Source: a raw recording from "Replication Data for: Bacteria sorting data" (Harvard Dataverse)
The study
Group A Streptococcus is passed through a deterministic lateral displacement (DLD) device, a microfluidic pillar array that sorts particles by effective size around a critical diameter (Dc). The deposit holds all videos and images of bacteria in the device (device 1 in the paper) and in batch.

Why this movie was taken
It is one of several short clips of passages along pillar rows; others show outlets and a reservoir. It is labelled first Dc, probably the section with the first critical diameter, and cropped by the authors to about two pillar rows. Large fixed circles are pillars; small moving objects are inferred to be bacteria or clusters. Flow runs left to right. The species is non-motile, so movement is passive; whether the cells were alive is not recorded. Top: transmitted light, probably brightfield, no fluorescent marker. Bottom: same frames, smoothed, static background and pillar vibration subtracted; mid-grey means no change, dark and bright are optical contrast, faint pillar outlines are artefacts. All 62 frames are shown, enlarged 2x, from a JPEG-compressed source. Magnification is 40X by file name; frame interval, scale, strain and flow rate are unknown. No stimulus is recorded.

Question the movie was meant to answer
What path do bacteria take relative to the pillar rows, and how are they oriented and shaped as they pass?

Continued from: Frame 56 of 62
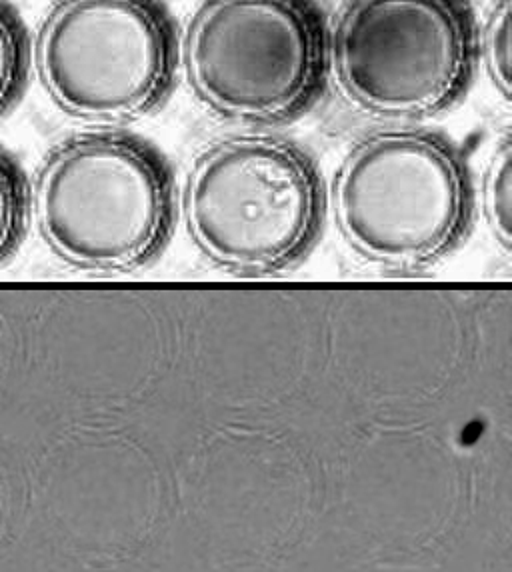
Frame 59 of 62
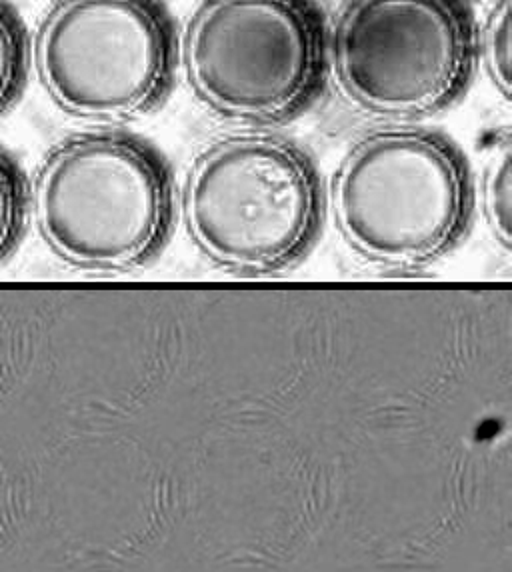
The larger bacterial particle is carried past the middle of its fourth gap and begins to rise toward the next lower-row pillar, the start of a probable fourth climb. Its centre is level at frame 57, then lifts slightly in frames 58 and 59. Its steps reach their shortest of this gap and lengthen a little by frame 59, so the slowing behind the third pillar has ended and the speed-up toward the next narrow lane is only just beginning.

The particle's raised leading end keeps tipping downstream, so its steep slant becomes a shallower one. This continues the same tumble, and here the fluid near the approaching pillar probably adds shear. At a similar stage of the second gap it stood almost upright, so this level crossing again does not need one fixed posture.

The small particle is lost among rim artefacts at the third pillar, leaving its path unresolved. A faint fringe at the cropped top drifts downstream, perhaps from another particle mostly out of view.

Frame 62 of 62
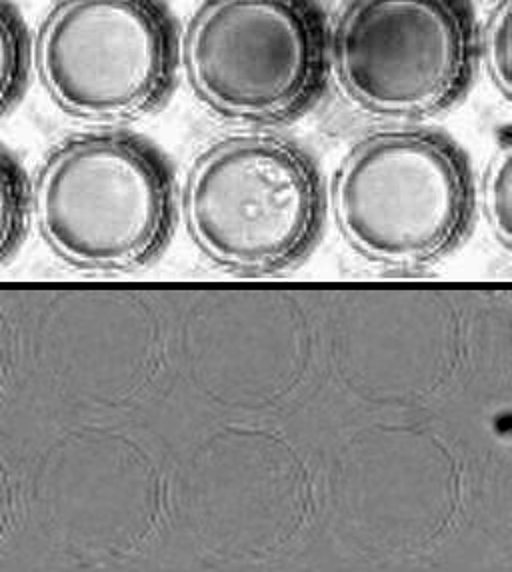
The larger bacterial particle is starting its fourth bump as it leaves the view. Its centre rises slightly in each frame beside the next lower-row pillar's upstream shoulder instead of turning into the gap. Its tilt also becomes shallower through frame 60, consistent with shear continuing to turn a passive chain toward the flow. By frames 61 and 62 the edge of the view cuts off its leading end, so its shorter outline and apparent slowing cannot be read as biology, and the fourth crossing is not seen to finish.

Over the whole clip, this particle stays in its lane past three pillars in differing postures while tumbling slowly, with no clear sign of bending or breaking. That fits an effective size above the local cutoff, probably a short chain or clump. The small particle was not seen to zigzag either, so this short stretch cannot establish where the cutoff lies. A longer track, showing whether lane changes ever occur, would be needed.

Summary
Group A Streptococcus cannot swim, so laminar flow carries it through the array. A particle's effective size, set by its length, width and posture, decides whether it stays outside the stream layer that turns through each gap.

One larger particle, probably a short chain or clump, entered the lane between the rows around frame 3. It rose over the upstream shoulder of three successive lower-row pillars (about frames 10–18, 25–31 and 40–49). It sped up two- to threefold into the first two narrow lanes and by about 70% into the third. Behind each pillar it sank slightly and slowed, then levelled across the gap. It began a fourth rise around frame 58 and was leaving the view at frame 62.

It tumbled slowly in one sense. It lay along the flow near frames 15–16, stood across it near frame 26, was roughly aligned again near frames 43–46 and upright near frames 50–53.

A smaller, fainter particle followed from about frame 26, somewhat slower, and was lost after about frame 57. Another crept along the upper row from frame 1, partly cropped. It was probably the one seen in the next upper gap at frames 34–42, having also been carried past its pillar.

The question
The movie answers partly. The larger particle keeps to its lane past three pillars and never drops through a gap (level crossings near frames 8–9, 24–25, 39 and 57). The first pillar left it about a third of its length farther from the row, and it passed all three crests at nearly the same distance from the pillar. This fits bumping, and the authors labelled the clip "displaced". However, a sub-critical particle can also cross several gaps between lane changes, so three crossings do not prove it exceeds the cutoff. The small particle was not seen to change lane either.

Orientation is clearer: the larger particle is not held in one posture and crosses gaps at different tilts (compare frames 25 and 40). Its shape is a compact oval, about a quarter of a pillar diameter long and faintly two-lobed at frame 10. Cells cannot be counted, and pillar rims distort its outline at the crests.

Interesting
1. The larger particle's tumbling is out of step with the pillars. Two successive half-turns took about 21 and 24 frames, against 14–16 per pillar. Rotation paused in the third gap and was quick beside the third pillar, as wall shear would predict. In other work the orientation of a bacterium in the gap decides its path through such arrays [PMC7770818], so effective size may vary from gap to gap. I am moderately confident of the rotation, less of the turn at the third pillar, where the rim distorts the outline. Tracking many chains of known length at higher magnification would test this.

2. The small particle is slower in the same lane. Compared at the same places it usually made about 60–80% of the larger one's speed, taking about 18 frames per pillar spacing against 14. It may have travelled nearer the floor, ceiling or pillars, so height as well as size could affect sorting. The speed difference is fairly sure; the cause is a guess. Focal stacks or beads at known heights would separate these.

3. The larger particle passed close to three pillars without visible sticking, bending or breaking, and its total optical darkness was the same within about 5% in all four gaps, so it probably lost no large part. Chains this short may behave as nearly rigid bodies, and adhesion may be weak here. Confidence is low from one poorly resolved particle. Comparing longer chains, faster flows and differently coated pillars, with a viability stain, would test it.

